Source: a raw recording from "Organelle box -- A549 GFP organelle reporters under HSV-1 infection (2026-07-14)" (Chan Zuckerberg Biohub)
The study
Live A549 human lung adenocarcinoma cells, each well carrying one GFP-tagged organelle marker, are left uninfected or given mCherry-tagged herpes simplex virus 1 (HSV-1) at MOI 3 and imaged on a spinning-disk confocal.

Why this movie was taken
It is one of 32 infected fields (wells C5, D5) filmed with this marker, alongside 18 uninfected fields (A5, B5), so that an organelle can be compared with and without virus. It was not chosen for what it shows. Four panels show one field: top left, GFP-tagged PNPLA2, a marker for lipid droplets (maximum projection, which may not span the cells' whole depth); top right, label-free phase, one plane; bottom left, the virus's mCherry, which fills infected cells, one plane; bottom right, Hoechst (DNA), one plane. There are 6 frames, at 0, 3, 6, 9, 12 and 15 h after virus was added; 0.351 µm per pixel. Cells can move, divide or detach unseen between frames. Fluorescence is shown with gamma 0.7 at fixed contrast and the brightest parts can saturate; bleaching, drift and focus are not corrected.

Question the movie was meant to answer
Do the PNPLA2-GFP signal, cell shape and nuclei change over 15 h after HSV-1 is added, and if so when, and how does this relate to the viral mCherry signal in each cell?

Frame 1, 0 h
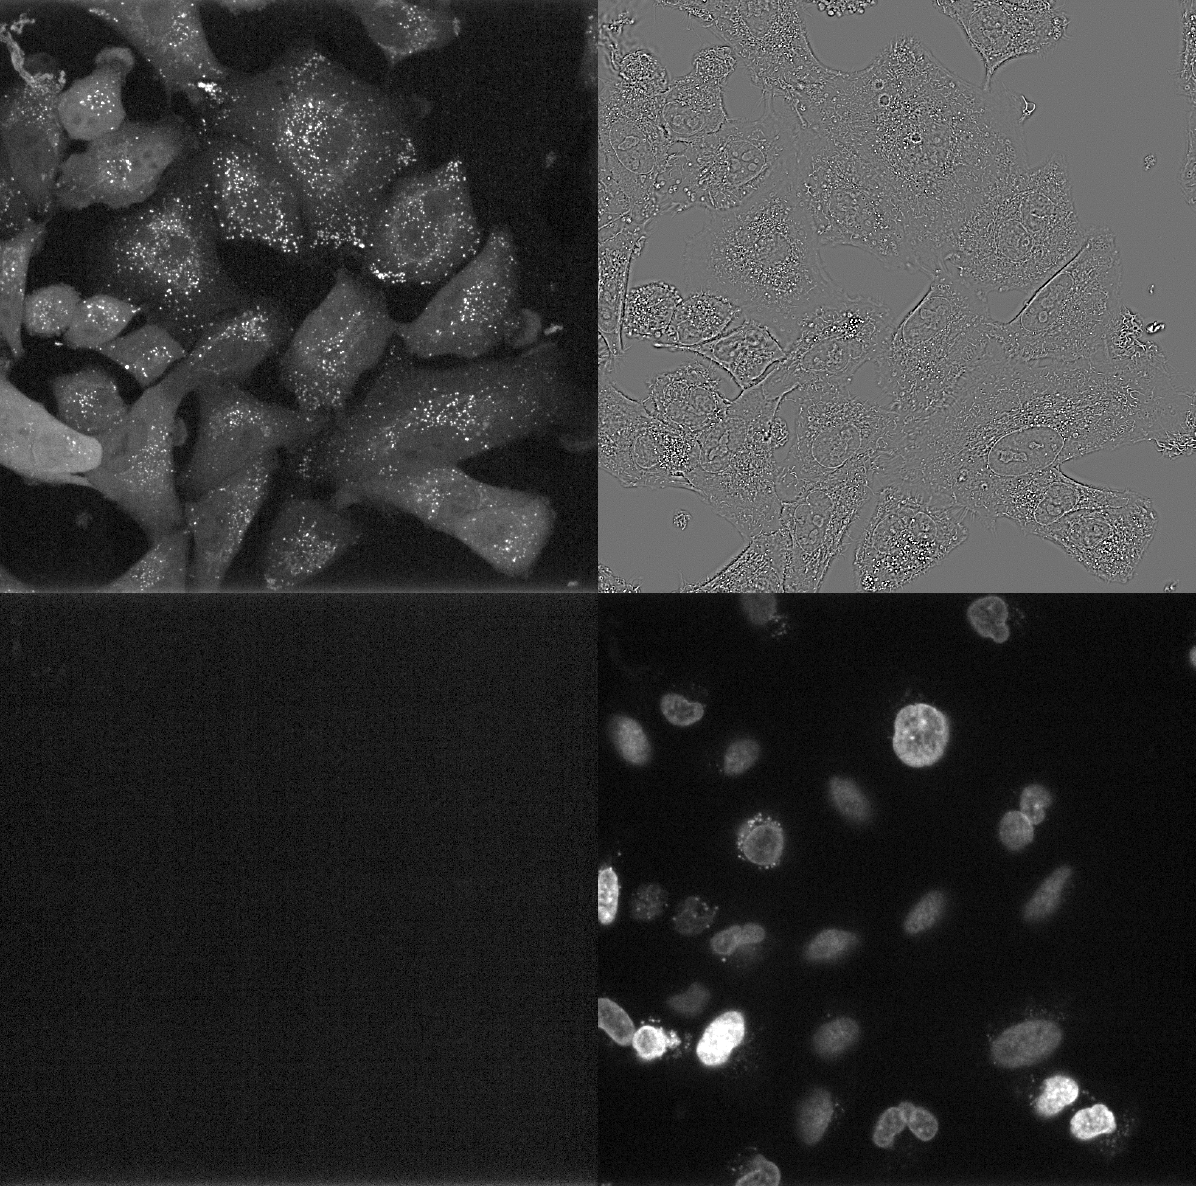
These A549 lung epithelial cells carry GFP-tagged PNPLA2 (ATGL), the lipase that starts triglyceride breakdown. In other cells, it reaches lipid droplets from the ER, and partners such as CGI-58 and G0S2 turn its activity up or down [PMC3198459], so GFP puncta report where the enzyme sits rather than how fast it works. Here each cell holds many puncta, often gathered around the nucleus and in some cells also near the edge, over a diffuse pool that is probably cytosolic and ER-bound. Cells differ in the balance: one at the left edge is mostly diffuse and bright, whereas several broad, flat cells are dim with sharp puncta.

HSV-1 delivers its DNA to the nucleus, expresses genes in waves and replicates there, typically over several hours, and mCherry will mark cells that reach viral expression. At MOI 3, about 95% of cells should receive infectious virus if it distributes randomly.

No cell shows mCherry yet, as expected before viral protein accumulates. Most cells are spread and attached, with intact oval or lobed nuclei, but some variation precedes infection: a cluster on the left is already compact, and at least four nuclei stain several-fold more strongly for DNA than their neighbours. One of these, with specks beside it, belongs to the spread, bright, diffuse cell. Similar bright nuclei and perinuclear specks occur in uninfected wells, so they probably reflect DNA content or dye uptake rather than death. This is the baseline for each cell.

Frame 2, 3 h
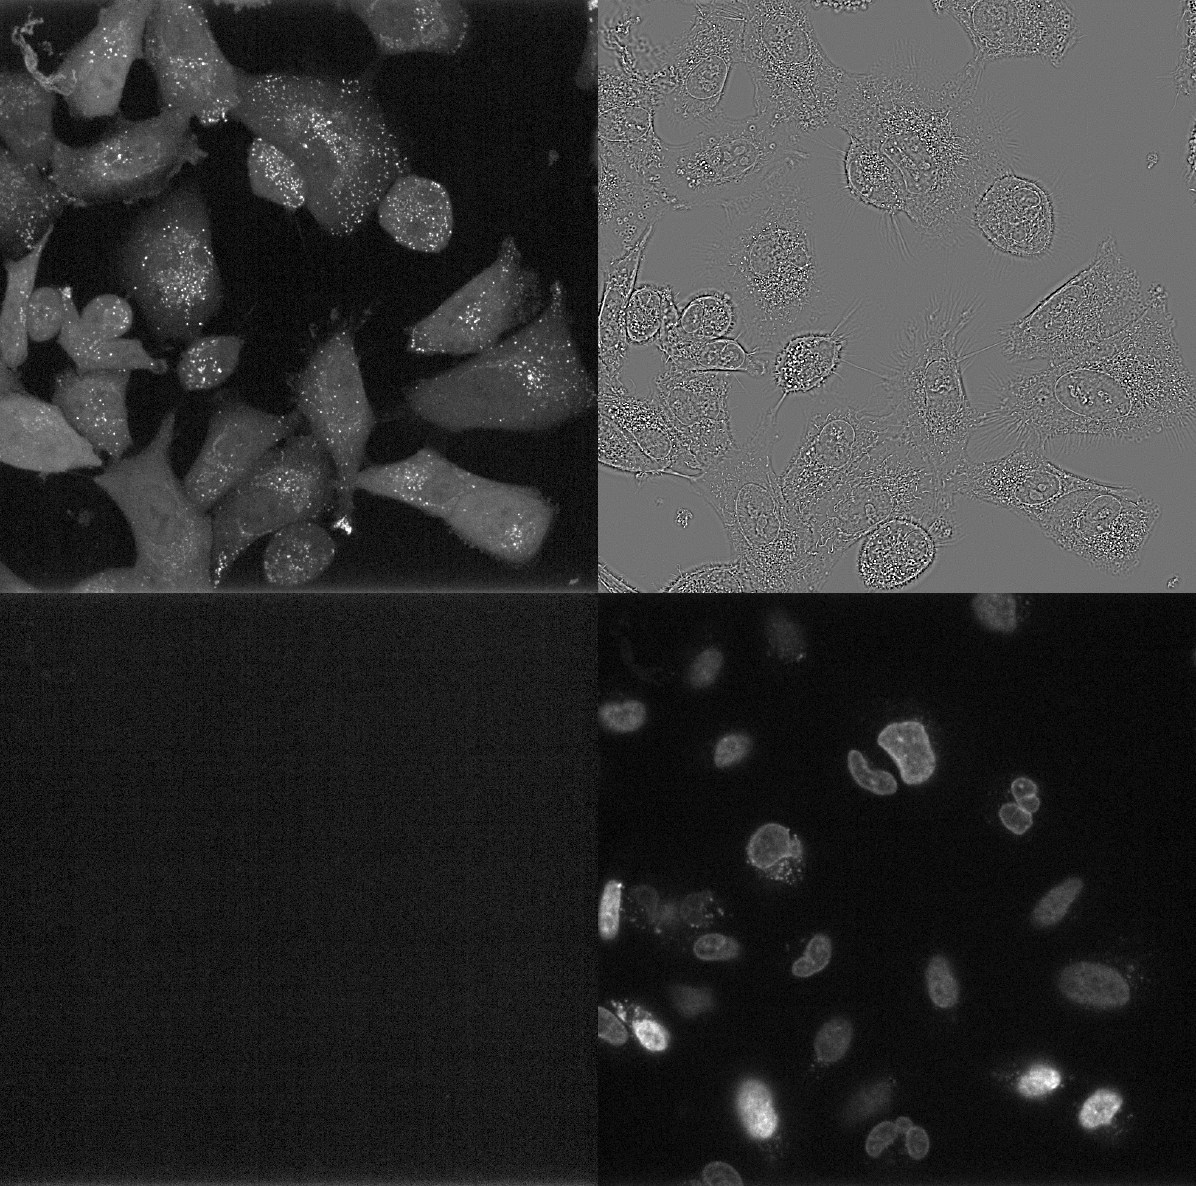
Several cells have pulled in their edges and lost contact with neighbours, before any has made detectable mCherry. At least four have become compact or nearly round, and phase shows fine fibres around them and other shrinking cells, probably retraction fibres still anchored to the substrate. Uninfected fields behave the opposite way: over the same 3 h their cells spread, and the area they cover grows by roughly a tenth, while here it falls by about a sixth. Early virus action, or something delivered with the inoculum, is therefore a better explanation than normal motility. ICP0, an early viral protein, can dismantle microtubules in other cells [PMC2882321], though nothing here reports that.

Nuclei of the compact cells remain interphase-like, which argues against mitotic rounding. In two of them a nucleus that was oval at 0 h is now bent or lobed, probably deformed by contraction; in the other two it was already lobed or doubled before the cell retracted.

PNPLA2 puncta persist and crowd into the smaller footprints, while edge clusters have largely dispersed. One spread cell beside the bright, diffuse one has fewer distinct puncta, so droplet turnover or enzyme release is possible, though focal depth could contribute.

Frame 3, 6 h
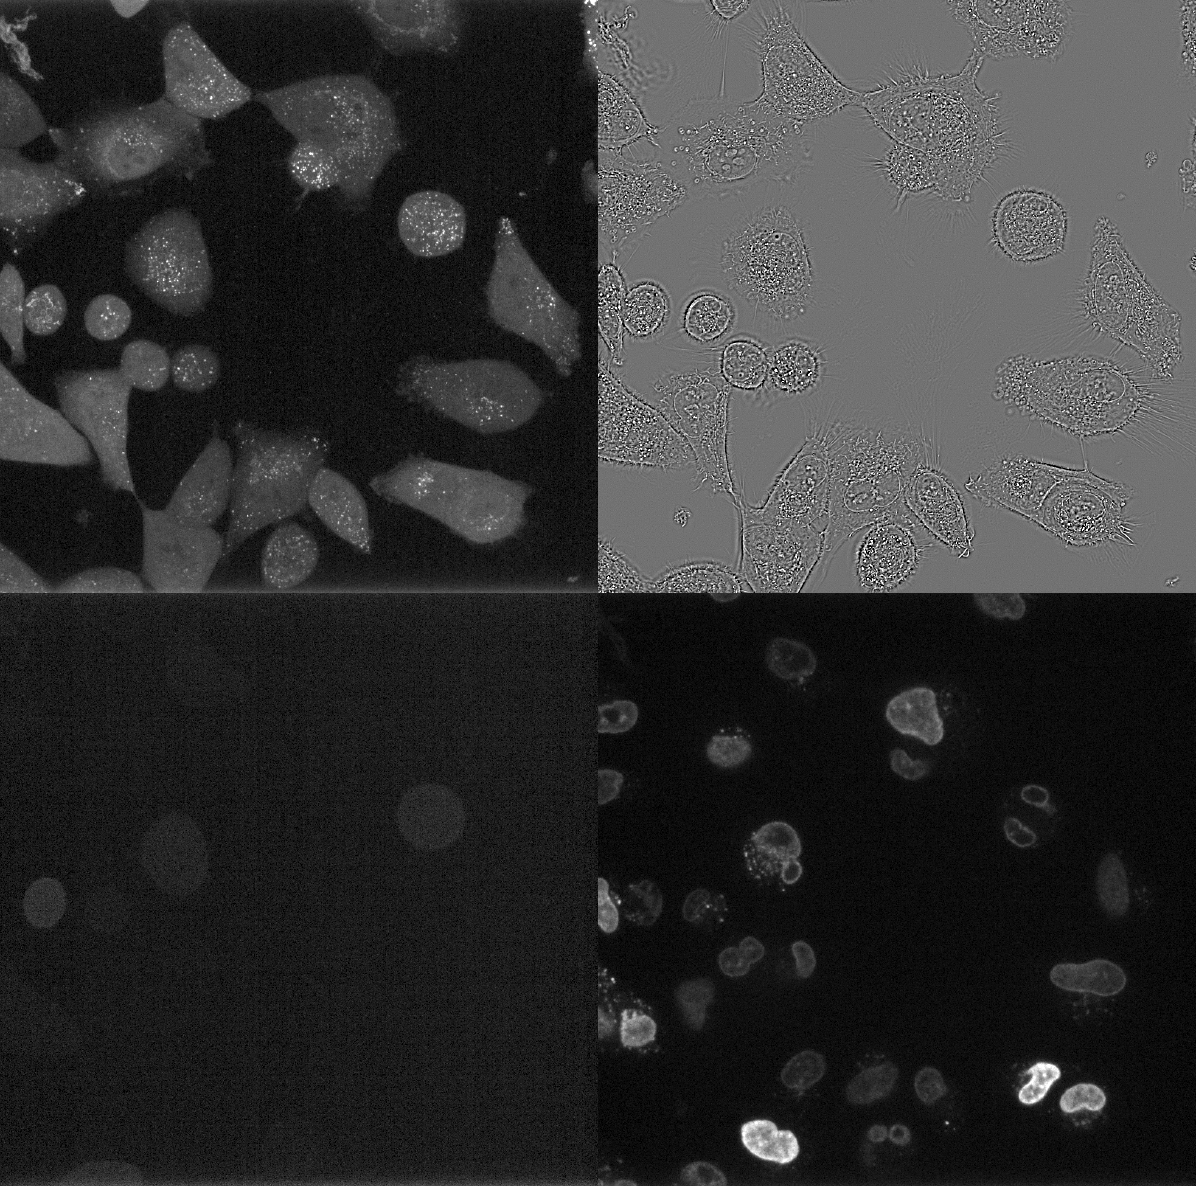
The first infected cells have now reached detectable viral expression: mCherry fills four cells clearly though faintly, two round ones, an isolated, still partly spread one and one cut by the lower edge. At least four more are just above background, including the upper triangular cell and the bright, diffuse one. Most cells remain below detection, so infection is advancing unevenly. At MOI 3, that probably reflects differences in viral dose and speed of gene expression more than missed exposure; in other work with a standard inoculation, onset differs between cells by more than 3 h [PMC5671993].

The cell sheet keeps loosening. Cells in the left cluster have rounded apart, and several spread cells have narrowed, while uninfected cells go on spreading. The right-hand mCherry cell had rounded by 3 h, consistent with virus-driven loss of adhesion before the reporter shows. The left-hand one was compact from the start, so its shape says little, and other round cells still lack mCherry.

PNPLA2 puncta look smaller and dimmer in many spread cells, with or without mCherry, while round cells keep dense, bright puncta. Puncta dim at least as much in uninfected fields, so this is probably bleaching or culture time rather than virus. The round mCherry cell on the right has nuclear lobes with bright Hoechst rims and darker centres. HSV-1 replication compartments can push chromatin outward, but weaker rims preceded mCherry and similar lobes occur without it.

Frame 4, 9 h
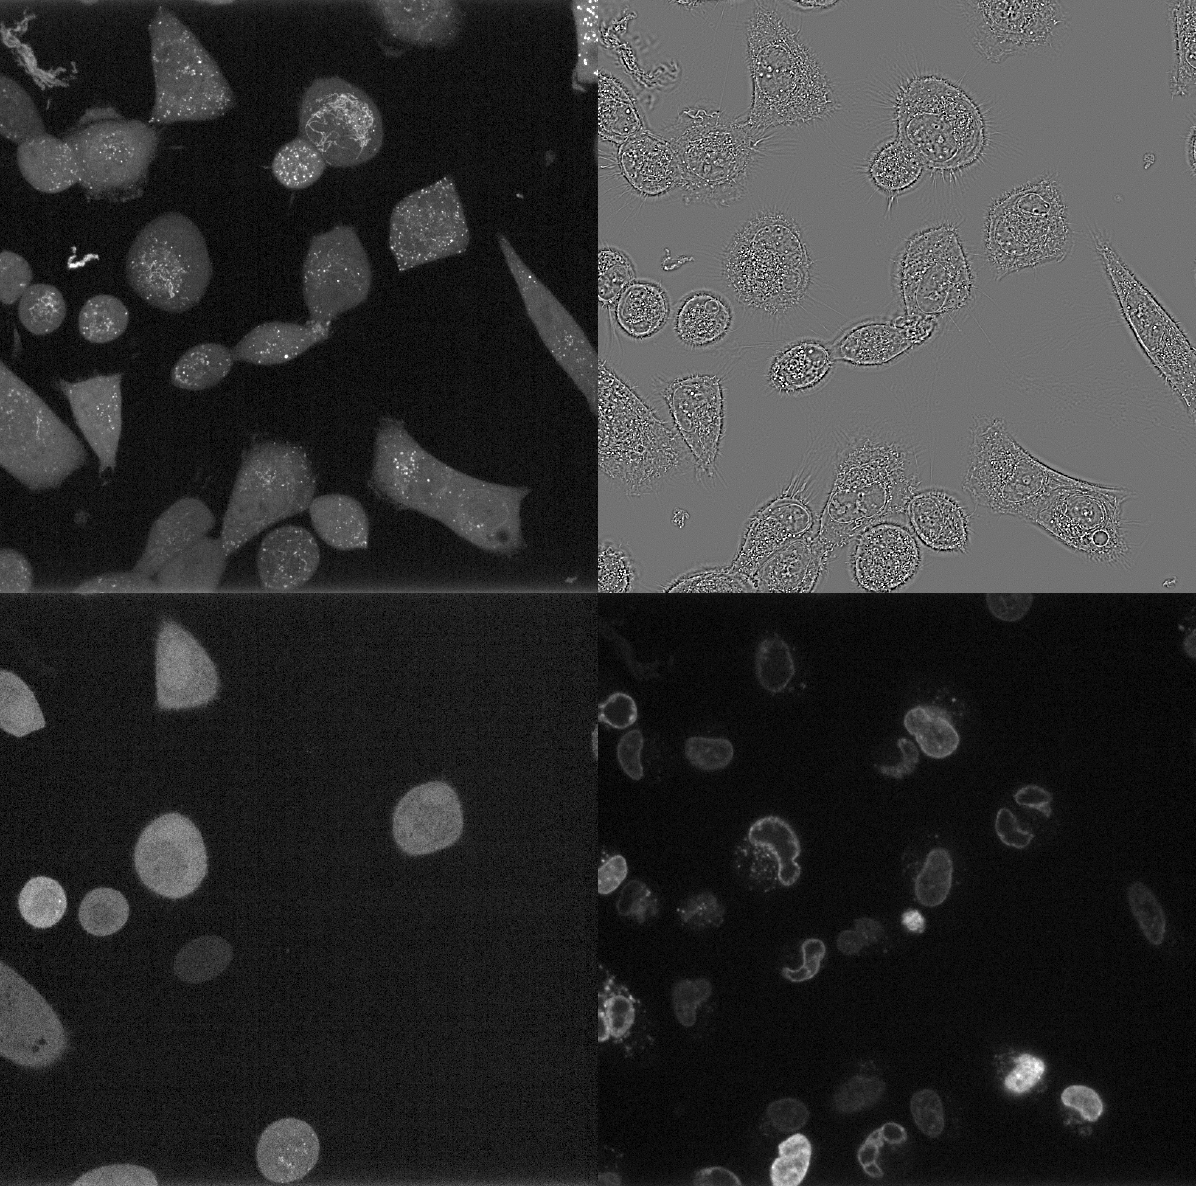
Viral gene expression has accelerated sharply: about a dozen cells now contain mCherry, and those clear at 6 h are roughly six- to twelvefold brighter. Four that were barely above background at 6 h are now strong, and one at the left edge has gone from undetectable to strong within 3 h, while many remain negative.

The nuclei now separate more clearly by infection. In most mCherry cells, DNA lies in a bright rim around a Hoechst-poor interior. The partly spread mCherry cell's nucleus was filled at 6 h and is now a rimmed crescent. Most negative nuclei remain filled, as they do in uninfected wells. This strengthens the case for expanding viral replication compartments marginating chromatin, which coincide in other cells [PMC6832731], though no replication marker is present.

Shape stays only loosely tied to mCherry cell by cell: the right-hand positive cell has gone from round to angular, while a broad negative cell above it has rounded up. That negative cell's PNPLA2 is now strikingly threadlike, and shorter threads appear in some positive cells. These may be aligned droplets or enzyme on ER. Uninfected cells show fine reticular and perinuclear signal but no such long threads, whereas a second infected well has them, so the threads are probably linked to infection even where mCherry is not yet detectable. A compact Hoechst body beside blebs is probably a dying cell.

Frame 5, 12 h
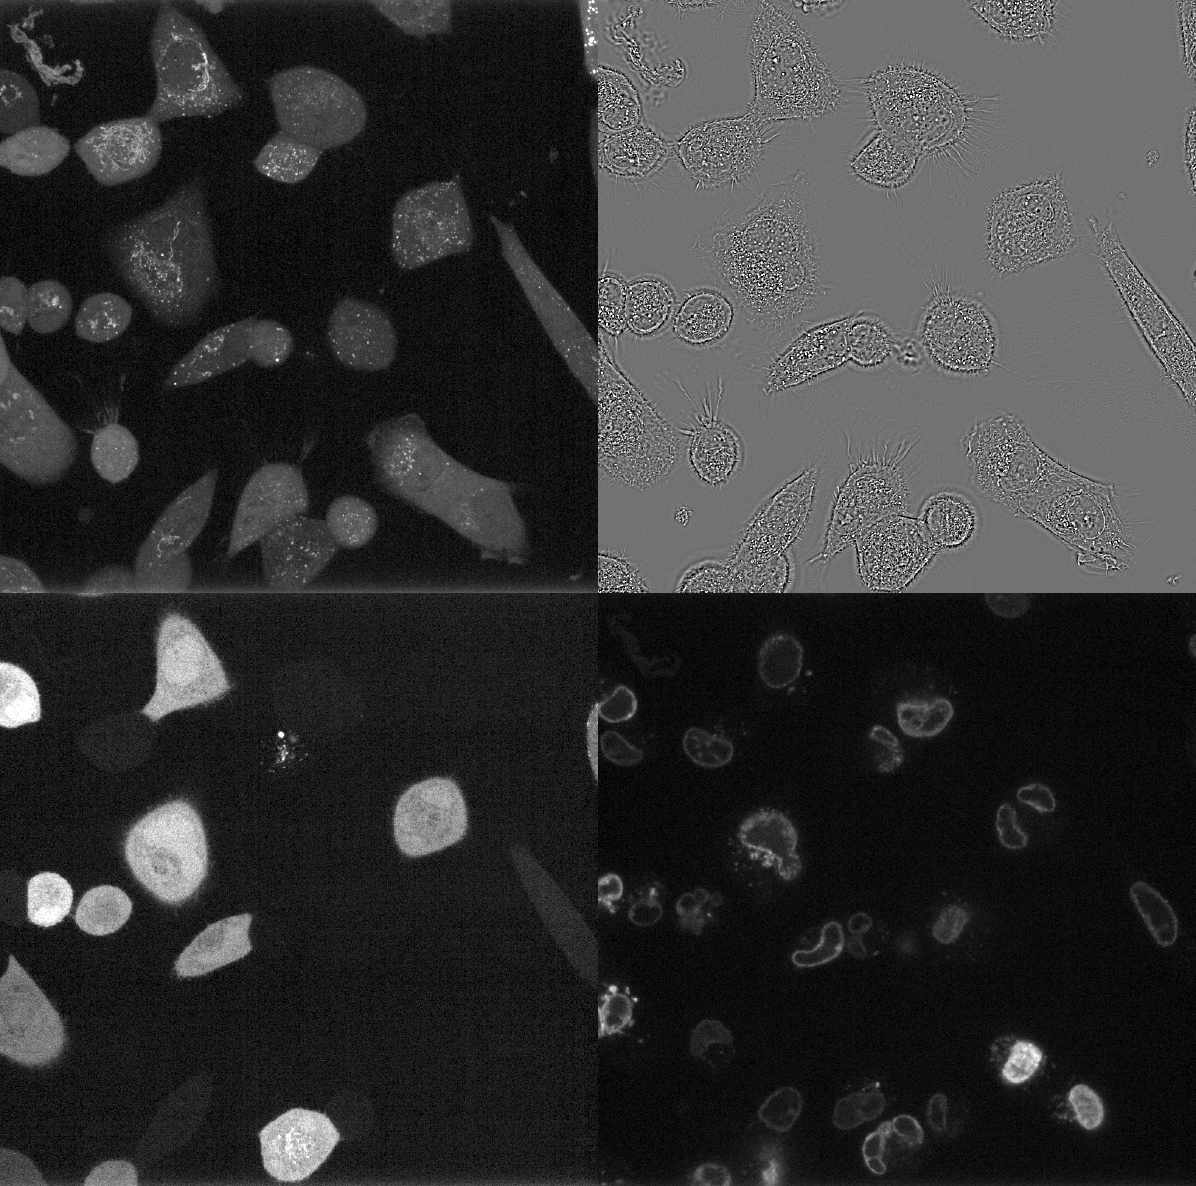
Infection is now catching up in the slower cells while viral expression keeps rising in the early ones. Nearly all the mCherry-positive cells from 9 h are brighter, and at least six previously negative ones now show faint signal, including the right-hand spindle cell and the large round cell that carried threads. In both, a nucleus that was mostly filled at 9 h now has a DNA rim around a darker interior, so chromatin margination probably begins near the reporter's detection limit. The broad negative cells at lower right keep bright, filled nuclei.

The large cell was therefore probably already infected when its threads showed at 9 h. Its threads are now gone, leaving mostly diffuse PNPLA2-GFP, while long threads have appeared in two strong mCherry cells and a faint one. Long threads are absent from the uninfected fields examined and recur in another infected well, so infection may transiently relocate the enzyme or its droplets, at different stages in different cells.

Individual shape remains a poor guide to reporter level: one strong mCherry cell has re-spread, while a negative wedge-shaped cell has rounded onto retraction fibres. Across the field, though, cells cover about half their starting area, whereas uninfected cells have expanded. The large cell's small neighbour holds granular mCherry without cytoplasmic fill. Uninfected cells show no such granules, so autofluorescence is unlikely; engulfed remains of an infected cell or a concentrated reporter are possible.

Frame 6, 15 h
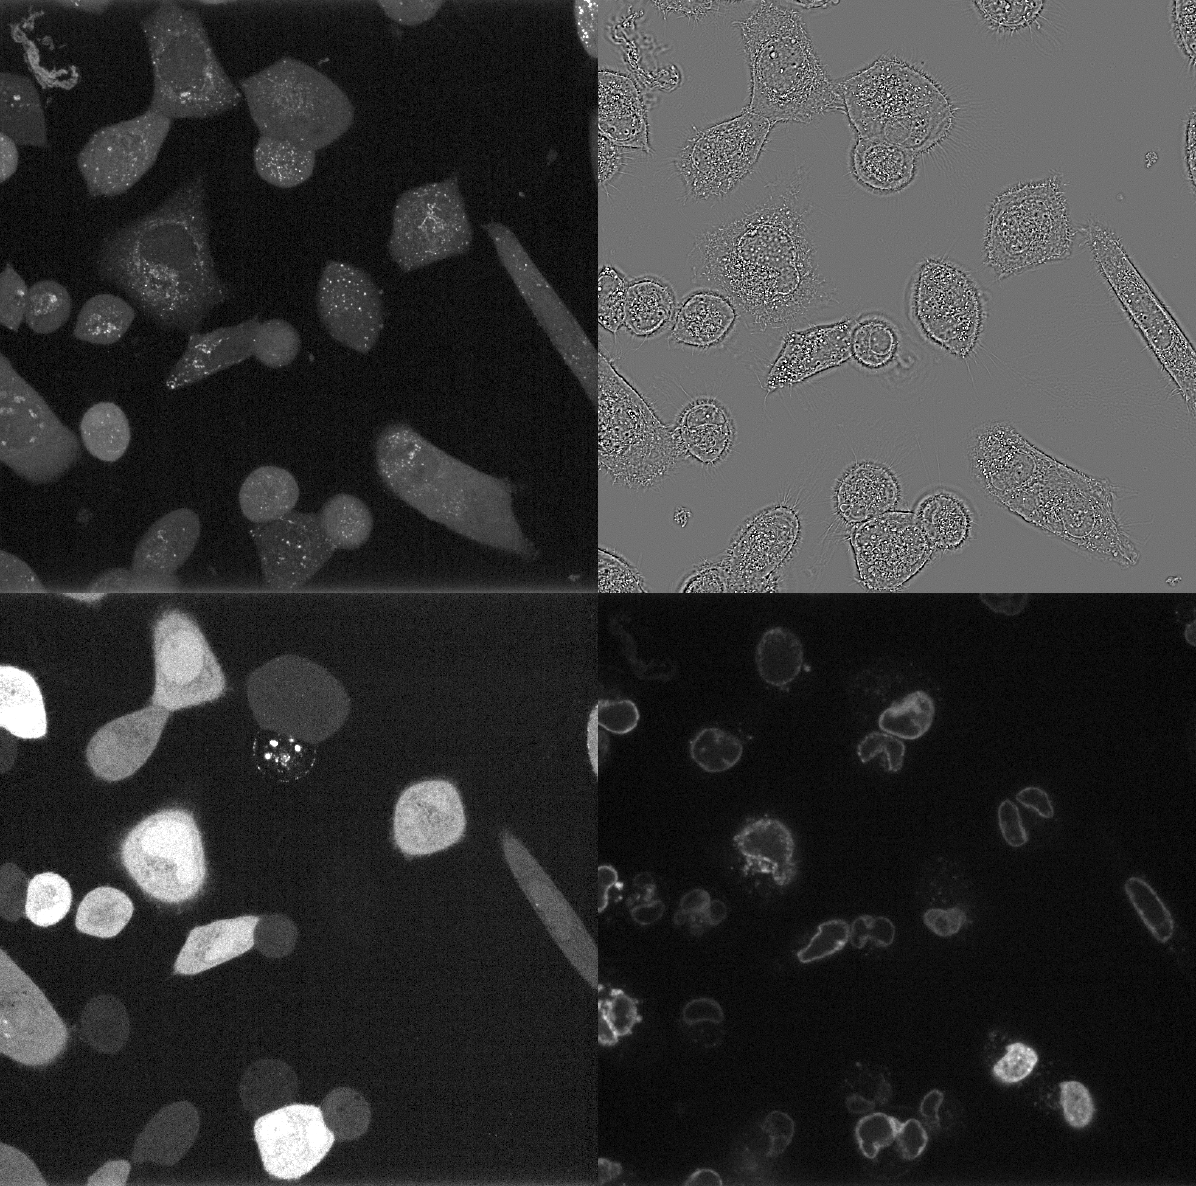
By 15 h viral expression has reached nearly all the remaining cells, leaving the two broad cells at lower right as the clearest exceptions, with another cut by the top edge. The central lens-shaped cell is only just above background. The cell that had retracted onto fibres by 12 h and the fibre-bearing wedge beside the brightest lower cell are now round and clearly, though faintly, mCherry-positive. The first also has a rimmed, crescent nucleus. The central cell followed the same order: it was round at 12 h and its first clear signal comes now, as it has elongated again. Retraction therefore came before a clear reporter signal in these cells, probably as infection weakened adhesion, and rounding need not be permanent. The two cells still without signal are also among the most spread.

The long PNPLA2 threads seen at 12 h have largely broken into puncta or faded, while the right-hand angular positive cell has gained a branched one. This supports a transient, unsynchronised rearrangement, which uninfected cells do not show at this time.

The granular cell now has bright mCherry bodies over a rimmed nucleus and a ring of edge specks. The rim favours an infected cell with an abnormally localised reporter over engulfed debris; in other infected fields, bright mCherry bodies also occur inside cells that are otherwise filled with reporter.

